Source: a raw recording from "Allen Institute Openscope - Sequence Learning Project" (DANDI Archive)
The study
Head-fixed mice on a running wheel passively watch three 2 s natural movie clips (A, B, C) while two-photon microscopy images four visual cortical areas at two depths each. The collection was made to ask whether cortical neurons come to predict a learned sequence, and whether this is common to several areas.

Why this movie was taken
It is one unselected excerpt, so it may be uneventful. It comes from a training session with no earlier one on record, 16 min in, repeats 161-171 of 500 of A-B-C. Awake male mouse 690567, 141 days old (Cux2-CreERT2;Camk2a-tTA;Ai93), area PM, 271 µm deep. GCaMP6f in upper-layer excitatory neurons brightens when a cell fires. Left: fluorescence. Right: same field as dF/F against each pixel's median in this clip, black 0% to white +59%; flickering speckle is noise. 142 frames, about 0.42 s apart, 0-59.32 s; 1.21 µm per pixel. Clips run back to back: C at 0.8 s, A at 2.8 s, B at 4.8 s, and so on. Running (3 s means): 17-59 cm/s from 12 to 27 s, 5-56 cm/s from 45 s to the end, otherwise 0. Four raw frames are averaged per frame, shrunk and smoothed; motion was corrected by the authors, bleaching was not corrected.

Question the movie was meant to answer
Which cells change in brightness, when, and does this relate to the clips, their order or running?

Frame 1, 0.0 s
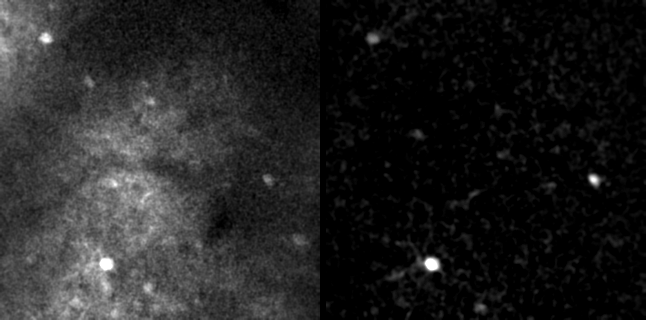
This is a patch of area PM, a higher visual area that receives input from primary visual cortex. The labelled cells are excitatory pyramidal neurons of the upper layers, here probably deep layer 2/3. When one spikes, calcium enters through voltage-gated channels and binds GCaMP6f. The sensor brightens within tens of milliseconds and fades over several hundred, so each 0.42 s frame reports recent bursts rather than single spikes. The diffuse glow between somata is neuropil, the pooled signal of dendrites and axons, and the dark patches are probably blood vessels or their shadows.

The experiment asks whether neurons simply respond to clip content or, after many A-B-C repeats, also come to carry its order, and running could change their gain independently of either.

Now the mouse is still and clip B is in its last second. Activity is sparse: one neuron is strongly active, and faint processes reaching from its soma in dF/F suggest calcium in its proximal dendrites too. A second, well-separated neuron is clearly above its median although its raw fluorescence is modest, and a few others are weakly raised. Most of the network is near baseline. One frame cannot show whether B drove these cells or they fired spontaneously.

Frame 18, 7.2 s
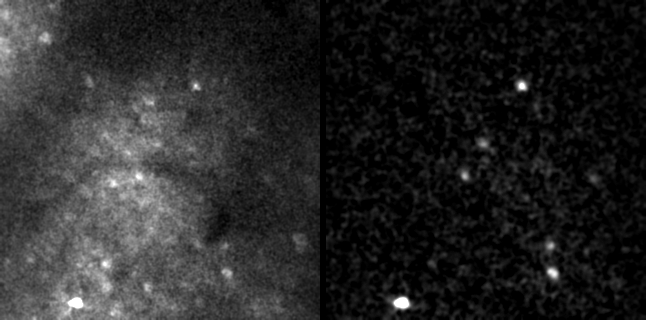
Activity passes between small, largely different groups of neurons while the mouse stays still, so this turnover needs no change in running. The cell that dominated at the start stays bright through C, fades during A and, after a second small rise at 5.9 s, is low again by 7.2 s. GCaMP6f decays within several hundred milliseconds, so the cell probably kept firing for part of that time.

Early in A a silent neuron flares strongly. At 4.2 s, 1.4 s into A, five more neurons brighten in a single frame: a close neighbour of that cell, a lower cell, a lateral cell and two adjacent upper neurons. Most fade within a second, so this was a brief, nearly synchronous burst, driven either by a moment in A or by the network itself. A cell on the lateral edge of the group, active in B at 0 s and dark through C, is bright again around the A-to-B transition and in B. That fits B preference or anticipation, but two cycles and frames about 0.42 s long cannot separate them.

Now, 0.4 s into C, a bottom-edge cell that rose during B, 1.1 s after its onset, is strongest, and a new upper cell fires. Neither was bright at nearly the same point in the previous C, so clip content alone does not fix these responses; probably single-trial variability or spontaneous firing contributes.

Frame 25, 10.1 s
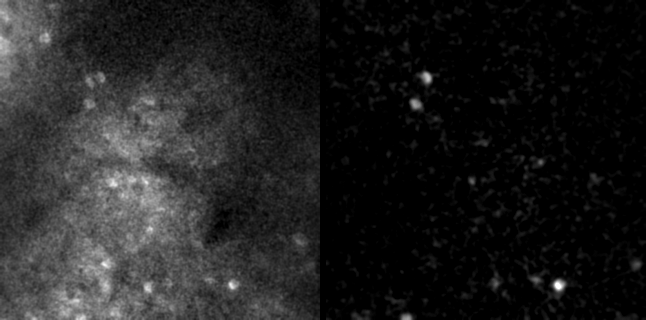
Activity thins out late in C, then returns in a partly repeated set of neurons about 0.9-1.3 s into A, with the mouse still at rest. The bottom-edge cell stays very bright until 8.8 s, too long for GCaMP6f to be fading from one burst, so it probably kept firing. By 9.3 s it is weak. The upper cell that fired at 7.2 s has lost more than half its signal one frame later, as expected after a brief burst, and rises weakly once more at A onset.

At 9.3 s, 0.5 s into A, the network is almost silent, with no flare like the strong early one in the previous A. At 9.7 s a central neuron and several lower ones brighten together. By 10.1 s most have faded, but one lower cell has strengthened, and two adjacent upper neurons have come on, their ring-like somata fitting a sensor largely excluded from the nucleus. The same lower cell and the same upper pair fired together at 4.2 s, 1.4 s into the previous A; now they fire 1.3 s in. A three-cell set returning at the same moment favours a visual event in A as the cause, although two cycles cannot exclude a recurring spontaneous burst.

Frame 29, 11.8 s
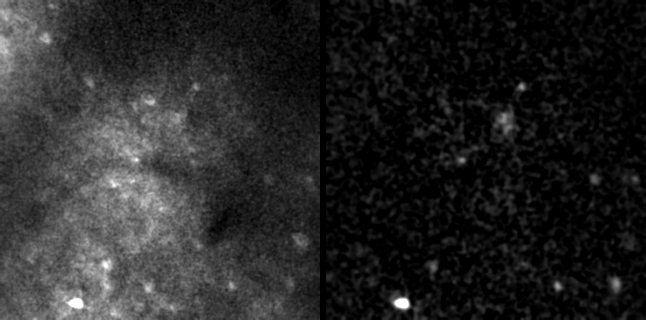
Firing passes through another set of neurons across the A-to-B change, while the mouse is still at rest. The two upper neurons fade by 10.5 s, about 0.3 s before B, as the lateral-edge cell fires strongly and then dims over the next second, as expected from GCaMP6f decay after a burst. This cell also came on late in the previous A, at 4.6 s, so a late-A response or anticipation of B gains some weight. An upper cell is already faintly raised at 10.5 s; it and a central neuron are bright at 10.9 s, almost at B onset, which one transition cannot interpret. A lower neuron fades, then brightens again at 11.4 s, so it fired a second time.

At 11.8 s, 1 s into B, the bottom-edge neuron that had fired through the previous C, silent one frame earlier, is again the strongest cell, probably through a high-frequency burst. It also rose 1.1 s into the previous B, so a repeated response to B is possible. Background dF/F is also slightly raised, with a diffuse patch wider than a soma. This probably reflects neuropil activity, perhaps rising arousal before running, although a small focus shift could mimic it.

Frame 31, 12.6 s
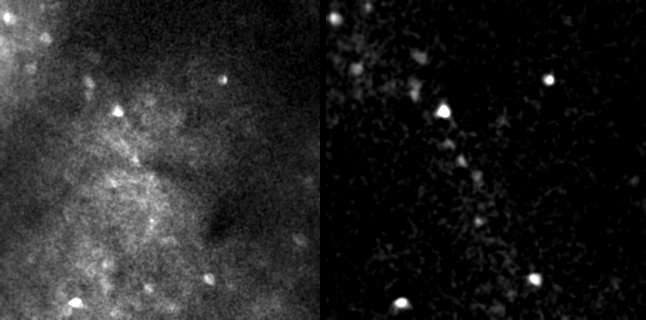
More neurons become active together late in B, as the mouse enters the window in which running begins. By 12.2 s a previously silent upper neuron is strongly active, while an isolated upper cell and a lower cell are only beginning to rise. Both are bright by 12.6 s, along with a cell in the upper corner. The bottom-edge neuron stays bright from 11.8 s, so it probably kept firing.

In primary visual cortex, pyramidal responses increase during locomotion (PMC5030095), probably helped by acetylcholine and noradrenaline. In area PM, however, activity during stimuli often falls as running speed rises (PMC8967903). Arousal could still recruit these cells; late-B drive or anticipation of C, 0.2 s away, fits equally well. The 3 s running averages cannot place onset finely enough to decide.

Running can also shift the brain in depth. Several weakly active cells fade as others appear, and background dF/F drops on one side while faint spots line up across the middle, so some changes may be focus rather than calcium. The earlier diffuse patch is more compact at 12.2 s, so it may have been a slightly defocused soma rather than neuropil.

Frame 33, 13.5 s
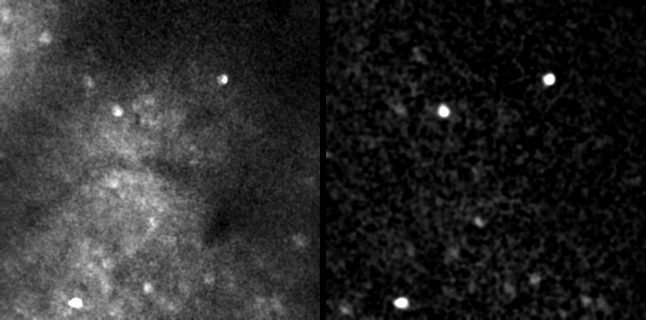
Activity narrows to three strongly active neurons as C begins, even though the mouse is now inside the running window. The bottom-edge, upper and isolated upper cells stay bright to 0.7 s into C, so they probably kept firing across the clip change. The lower-side cell fades over two frames, as expected after a burst, and the corner cell dims at once. No strong new cell appears at C onset, so neither C nor running visibly recruits the wider network yet.

The bottom-edge cell is the one that also rose about 1 s into the previous B and stayed bright through C. A response repeated around B-to-C has now been seen twice, at rest and with running; later cycles can test it.

Most of the faint spots below the upper neuron fade together by 13.5 s, while background dF/F evens out again. Such a joint, reversible change fits a brief focus shift, though calcium clearing from a thin dendrite could look similar. One spot peaks at 13.0 s and is still visible at 13.5 s, so it is probably a separate active cell.

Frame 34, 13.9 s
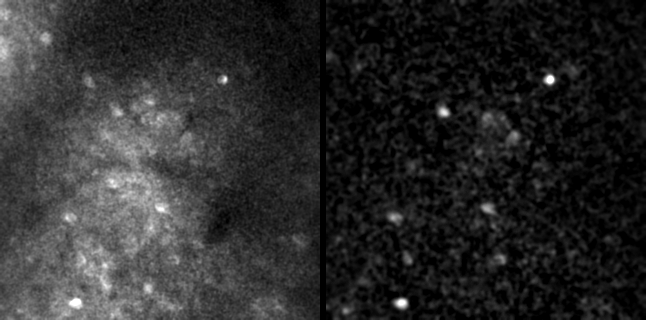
Several neurons spread across the patch become moderately active together 1.1 s into C, as the three previously dominant cells weaken. A central cell and one on the lower lateral side, both near baseline one frame earlier, are now clearly raised. A diffuse pair in the upper group and two lower cells are fainter. Most are far dimmer than the earlier flares, suggesting fewer spikes per cell. The upper neuron dims most, as expected if its burst has ended, while the isolated upper and bottom-edge cells remain strong.

The shared rise could be a response to a mid-C event or a gain increase during running. However, bright cells dimming as others appear is also what a small depth shift would produce, and running makes that likelier. The upper neuron keeps its lateral position, so sideways drift is not the cause, but depth is untested. Persistence and decay of the new cells over the next frames would favour calcium.

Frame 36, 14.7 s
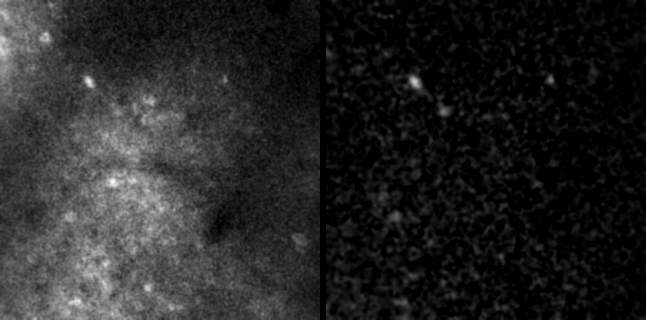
Activity in this patch thins sharply by 14.7 s, 0.1 s before A, although the mouse is probably still running. The isolated upper and bottom-edge cells, bright since late B, drop together by 14.3 s, fast but plausible for GCaMP6f once firing stops. The central cell fades over two frames, while the lower lateral cell stays bright at 14.3 s and only then decays. These staggered declines favour calcium transients over focus for the mid-C rise. Background dF/F also falls, but the tissue texture stays as sharp as at rest and the field moves sideways by less than 0.3 µm, so there is no clear sign of lost focus.

One upper lateral neuron does the opposite, rising faintly at 14.3 s and becoming the brightest cell by 14.7 s. Its soma was already visible at 13.9 s, so this is probably new firing: a late-C response, anticipation of A or spontaneous.

The bottom-edge cell has now risen about 1 s into B in two successive cycles. Its end is less fixed: it stayed very bright to the end of C last time but fell about 0.5 s before the end now. Two cycles are suggestive, not proof of clip locking.

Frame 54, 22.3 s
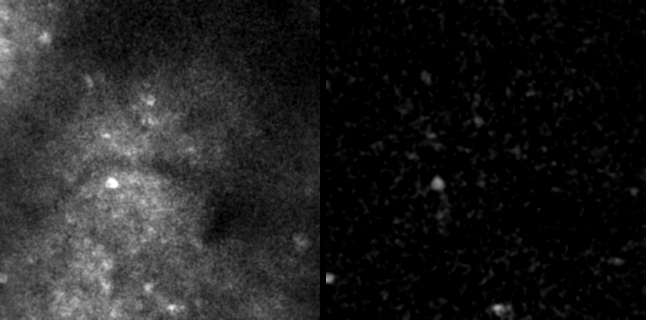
Small, changing groups of neurons keep taking turns to fire through about four clips, although the mouse is inside the running window throughout. Running therefore does not hold this patch in a uniformly active state, and background dF/F shows no sustained rise.

The clearest event comes in C. At 19.8-20.2 s, 1.0-1.4 s into the clip, the lower lateral and central neurons that rose together at 13.9 s fire together again, the lateral one now very strongly and still bright 0.2 s into A. The same pair at the same moment in two successive Cs suggests that something in mid-C drives them. The bottom-edge cell of the first two cycles stays dark, so its B-to-C response does not repeat.

The upper lateral neuron from late C has nearly faded by 16.0 s. By then, 1.2 s into A, one cell of the upper group is very bright, and it is near baseline by 17.2 s, consistent with a brief burst. It fires again, more weakly, 1.1 s into the next A, and is barely raised by 22.3 s. One of the upper pair from the first two As also rises, at 16.4 s. A small lower cell fires at A-to-B, then in C and into A, so one clip alone does not explain it.

By 22.3 s a central neuron brightens, with a faint trail that may be a dendrite.

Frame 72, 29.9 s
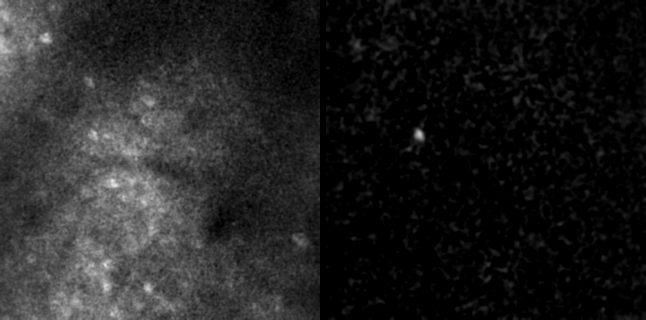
Small groups of neurons fire in turn, then the patch becomes very quiet around the time the mouse stops running. The small lower cell that fired at the last A-to-B change fires again across this one, at 22.7-23.1 s. In B at 23.6 s, an upper cell and a lower central cell replace the central neuron, whose calcium has largely cleared. That upper cell also fired 0.8 s into the previous B, so B drive is possible.

Only a lower cell is clearly raised as C begins, but at 25.2 s, 0.4 s into C, two upper-group neurons and a lateral one are bright together, and by 26.1 s others have joined weakly. The lateral and central pair that fired in the two previous mid-Cs stays dark, so its response is not obligatory even during running.

By 27.3 s, 0.5 s into A, almost all have decayed. Loss of running-related gain could contribute, but activity was also sparse at 24.8 s during running, and the same point in A was quiet at 9.3 s at rest. Late in A, at 28.6 s, a corner cell beside the one active in mid-C fires, with faint extensions that are probably dendrites; at 29.9 s one upper neuron is strongly active in B, so rest does not prevent firing.

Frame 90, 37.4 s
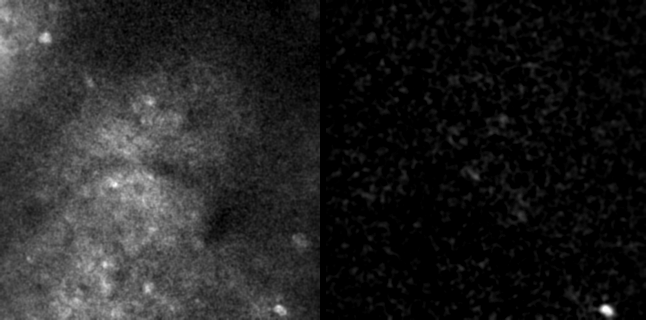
The patch stays sparse while the mouse is at rest, with one or two neurons firing strongly at a time. The upper neuron active in B has cleared by 31.1 s, and by 32.4 s, 1.6 s into C, almost nothing is raised. Mid-C again fails to recruit the lateral and central pair that fired at 13.9 and 20.2 s while the mouse ran. Rest could lower their excitability, but they also missed one C during running.

A bottom-edge cell flares 0.4 s into A and is already fading at 33.7 s, when the upper neuron that fired at 7.2 s comes on. Both have decayed by about 1.2 s later, consistent with brief bursts. Around the A-to-B change only weak cells are active, including the bright-baseline corner cell. It also rose around this change at 17.2 and 28.6 s, so a weak late-A or early-B response is possible, although it was faintly raised early in C too.

By 37.4 s, 0.6 s into C, a lower-corner cell near baseline in late B is very bright. It is not the bottom-edge cell of the first two cycles, but it had risen more weakly in C at 20.2 and 26.5 s. It was not bright 0.3 s into the previous C, so any C response is variable in strength and timing.

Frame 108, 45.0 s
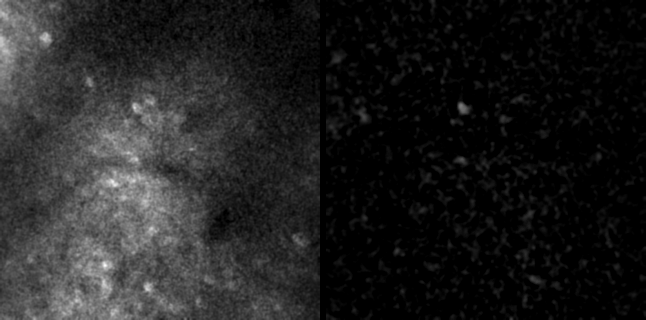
Firing stays sparse through the rest period, with one or two strongly active neurons at a time, most of which have fired earlier. The lower-corner cell has cleared by 38.7 s, when a central neuron, barely raised in early C, is bright 0.1 s before A. Late C can therefore accompany strong firing. At 40.0 s, in A, a lower cell and a weaker one on the opposite side are active; both have faded 0.4 s into B. The bright-baseline corner cell gives its strongest transient at 40.8 s, as A ends, close to where it rose at 17.2, 28.6 and 34.9 s, so it may respond around the A-to-B change.

An upper-group neuron and the lower neuron that dominated at the start are only faintly raised at 41.2 s, but both are strong by 42.5 s, late in B. They remain dimmer 1 s into C, probably through continued firing, and are near baseline 0.2 s into A. Shared B drive or chance could explain this overlap.

Mid-C at 43.8 s recruits neither a scattered group nor the lateral and central pair seen at 13.9 and 20.2 s. Those responses occurred during running, so state may gate them. At 45.0 s, as the running window opens, only one upper neuron is clearly raised.

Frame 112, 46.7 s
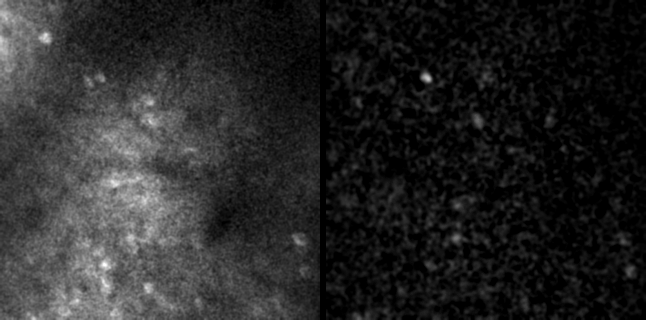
Activity turns over faster through A as the running window opens, with different neurons firing in turn rather than the whole patch switching on. The upper-group neuron has cleared by 45.4 s, 0.6 s into A, when a strongly active lower cell and a weaker cell nearer the centre appear. The weaker one is almost gone a frame later, while the stronger lingers dimly to 46.3 s, as expected if it fired a larger burst.

A second upper-group neuron rises at 45.9 s and stays moderately active; it also fired 1.1-1.2 s into A at 16.0 and 21.9 s. At 46.3 s, 1.4 s into A, an upper cell, silent one frame earlier, flares beside a dimmer soma, and is somewhat weaker at 46.7 s, 0.1 s before B. These are the adjacent upper neurons that fired together 1.3-1.4 s into the first two As, at 4.2 and 10.1 s, and one of them rose at 16.4 s. The repeated timing, at rest and with running, points to drive by late A. It is unreliable, since the following As gave only weak responses.

Background dF/F is slightly higher by 46.7 s, as it was near the earlier running onset. This could be arousal-related neuropil activity, but running could also shift focus.

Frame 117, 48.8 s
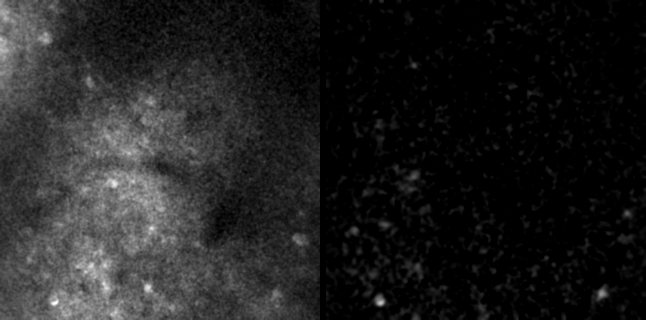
Neurons fire one after another through B, each burst brief, while the mouse is in its running window. The upper cell that flared late in A is nearly at baseline by 47.1 s, as a lower lateral neuron flares about 0.3 s into B. A second neuron beside the central group flares at 47.5 s. Both were near baseline one frame before their peaks and fade over about 1 s, as expected from GCaMP6f clearing after a single burst. Their staggered peaks could reflect different moments in B or independent spontaneous firing.

At 48.4 s, late in B, a lower cell and a bottom-edge cell appear together. The first has largely faded by C onset at 48.8 s, while the bottom-edge cell remains bright and another lower cell rises. This bottom-edge cell lies about 28 µm from the one that fired around B-to-C in the first two cycles and is a different neuron, so the earlier response has not returned.

Background dF/F falls, especially on the upper, vessel-dark side, so running is not steadily raising neuropil activity here, though a focus shift could contribute.

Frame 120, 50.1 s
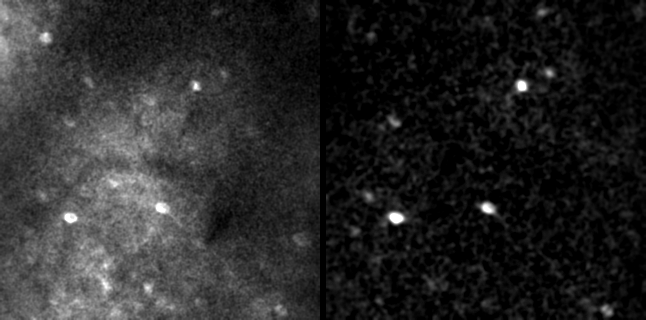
Firing builds through the first 1.3 s of C, from single cells to a scattered group, while the mouse is in its running window. The bottom-edge cell from late B is nearly at baseline by 49.2 s. A central neuron flares then and fades within a frame; by 49.6 s an upper and two lateral cells have risen moderately, beside a lower cell that is already active.

By 50.1 s three well-separated neurons, near baseline one frame earlier, are very bright, probably from high-frequency bursts. One lies right beside a lateral cell that has just dimmed, and the central one shows a faint process, probably a calcium-filled dendrite.

The lateral and central neurons are the same two that fired together 1.1 s into C at 13.9 s and 1.0-1.4 s into C at 20.2 s. They have now paired in three of the four running Cs so far and in none of the five at rest. This is good evidence for a mid-C response in these two cells, and it suggests, less firmly, that running gates it. The third, upper neuron has fired in all three clips and looks less tied to C. Background dF/F rises too, so a focus shift could contribute, but hardly explains such selective, recurring flares.

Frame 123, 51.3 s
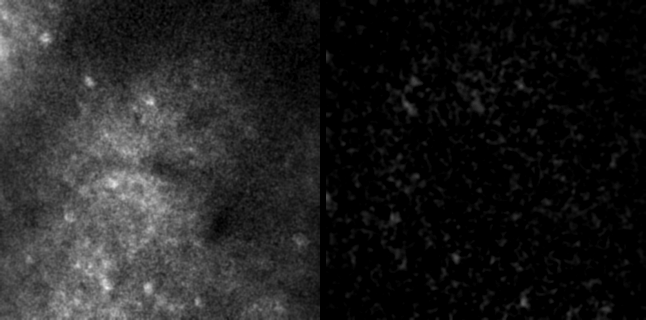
The mid-C group falls silent in stages, and by 51.3 s, 0.5 s into A, the patch is almost quiet although the mouse is in its running window. No strong new neuron replaces the three that flared. The central one is nearly dark within a frame, fast but plausible for GCaMP6f after a short burst. The upper and lateral neurons fade over about 1.2 s, so they probably had larger calcium loads or fired a little longer. These staggered declines at fixed positions favour calcium clearance over one shared focus shift, although background dF/F also falls by the end. A few upper cells stay weakly raised.

The patch was also nearly silent about 0.5 s into A at 9.3 s and 27.3 s, so loss of running-related gain is not needed to explain that earlier lull. Weak drive from early A is possible, but strong cells at this stage at 3.4, 33.2 and 45.4 s show the quiet is not obligatory.

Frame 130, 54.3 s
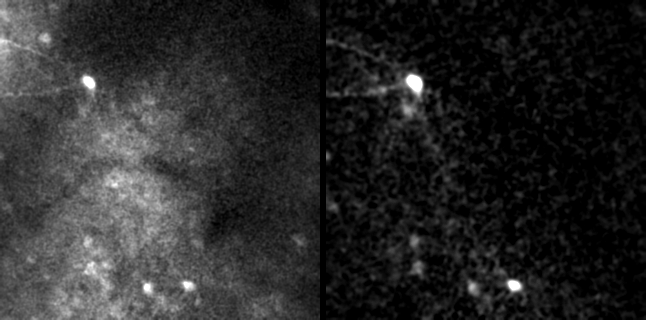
Firing passes from one brief single-cell burst to another in A and early B, then several cells fire together late in B, within the running window. An upper-group neuron rises at 51.7 s, peaks at 52.2 s, 1.3 s into A as in some earlier As, and is nearly at baseline by 53.4 s. A bottom-edge cell is bright 0.2 s into B and fades over about 1 s as a distinct neighbour starts to rise. It is the small lower cell that also fired across A-to-B at 16.8 and 22.7-23.1 s.

The isolated upper neuron builds over three frames to a very strong transient at 54.3 s, suggesting accumulating spikes. Two long, thin processes running up to it light up as well, probably its dendrites: back-propagating spikes could open their calcium channels. A weaker cell beside it, active in B at 17.7 and 23.6 s too, and several lower neurons are also raised. One of these had risen faintly 1.4-1.7 s into B at 12.2, 36.6 and 48.4 s, which fits weak late-B drive.

Background dF/F rises slightly, but focus alone hardly explains this selective, stepwise increase. The isolated upper neuron is the one that fired at the end of C at 14.7 s, not the one active late in A at 46.3 s, and so is not specific to B.

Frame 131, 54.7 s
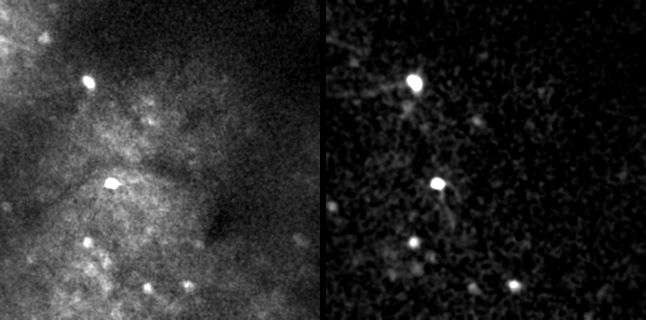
More neurons join the late-B group about 0.1 s before C, as a central cell goes from near baseline to very bright within one frame, probably through a high-frequency burst. Two faint processes leave its soma and light up with it, so calcium probably also entered its proximal dendrites. A lower neuron, weakly raised before, strengthens, so recruitment is staggered rather than one synchronous volley.

The isolated upper soma stays very bright while its long processes fade. Thin dendrites have more membrane per volume and can clear calcium faster than a soma, but a small focus shift during running could also hide them. The brightest lower cell dims only slightly, consistent with a decaying transient or weaker continued firing.

The group now spans the patch, as one did late in B at 12.6 s, also within a running window, but the strong members differ. The resemblance therefore says little about fixed late-B drive or anticipation of C; heightened excitability during running or chance remains possible, and 0.42 s frames cannot firmly exclude an early C contribution.

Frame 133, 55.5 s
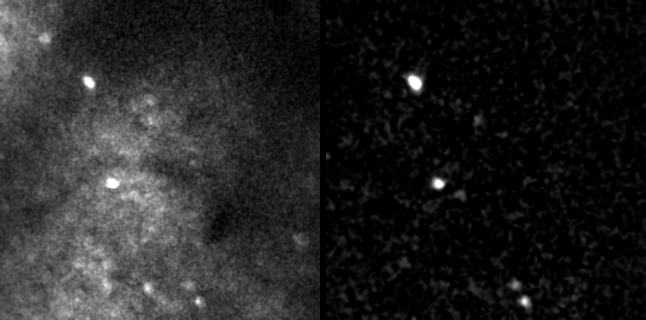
The late-B group narrows as C begins, leaving two strongly active neurons and one newly recruited cell 0.7 s into C. The isolated upper neuron stays very bright and the central one only shrinks and dims slightly, so both probably fired on across the clip change, although a large calcium load could prolong the signal. The central cell's processes fade first, like those of the upper neuron earlier.

The lower neuron that strengthened late in B is near baseline within one frame. That is fast even for GCaMP6f after a short burst, so a depth shift may contribute, but a shared shift alone would not easily spare the two bright somata. Near the bottom edge, one cell decays over two frames while its distinct neighbour rises faintly, then clearly, suggesting new spikes during early C.

This resembles 13.5 s, also running and 0.7 s into C, when few cells remained active. Running-gated carry-over from late B is possible, but two cycles cannot exclude chance.

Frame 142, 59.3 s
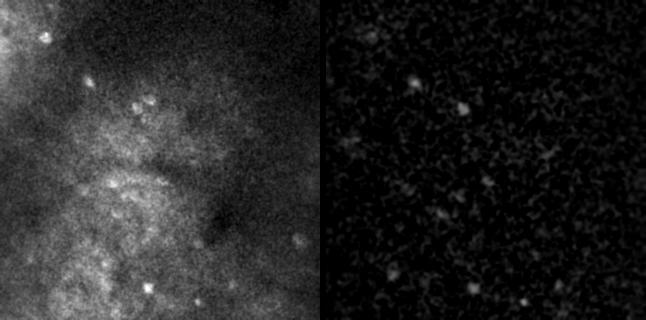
Firing shifts to a lower neuron in mid-C, then dwindles to mostly small, brief signals in A and early B, within the running window. This neuron, near its median at 55.5 s, is extremely bright from 56.0 s, 1.1 s into C, with faint processes beside its soma by 56.4 s that are probably calcium-filled dendrites. It stays bright into A and fades over about 2 s, consistent with continued spiking or a very large calcium load.

The central cell is almost clear by 56.4 s. The isolated upper neuron instead dims gradually until 59.3 s, too slowly for GCaMP6f to be reporting one burst, so it probably kept firing at a falling rate across three clips. No scattered group accompanies the lower neuron: of the lateral and central pair that fired in mid-C in three earlier running cycles, the lateral one is only faintly raised and the central one stays dark.

A cell near the central group rises as C ends. At 58.1 s, 1.2 s into A, a lower lateral neuron fires strongly, the one that joined the upper pair 1.3-1.4 s into the first two As. The bottom-edge cell active in early C has cleared by 56.4 s but is bright again 0.1 s into B. It has fired across A-to-B in at least four cycles, yet also at other times. By 59.3 s one upper-group neuron is moderately raised; running still recruits no sustained, patch-wide activity.

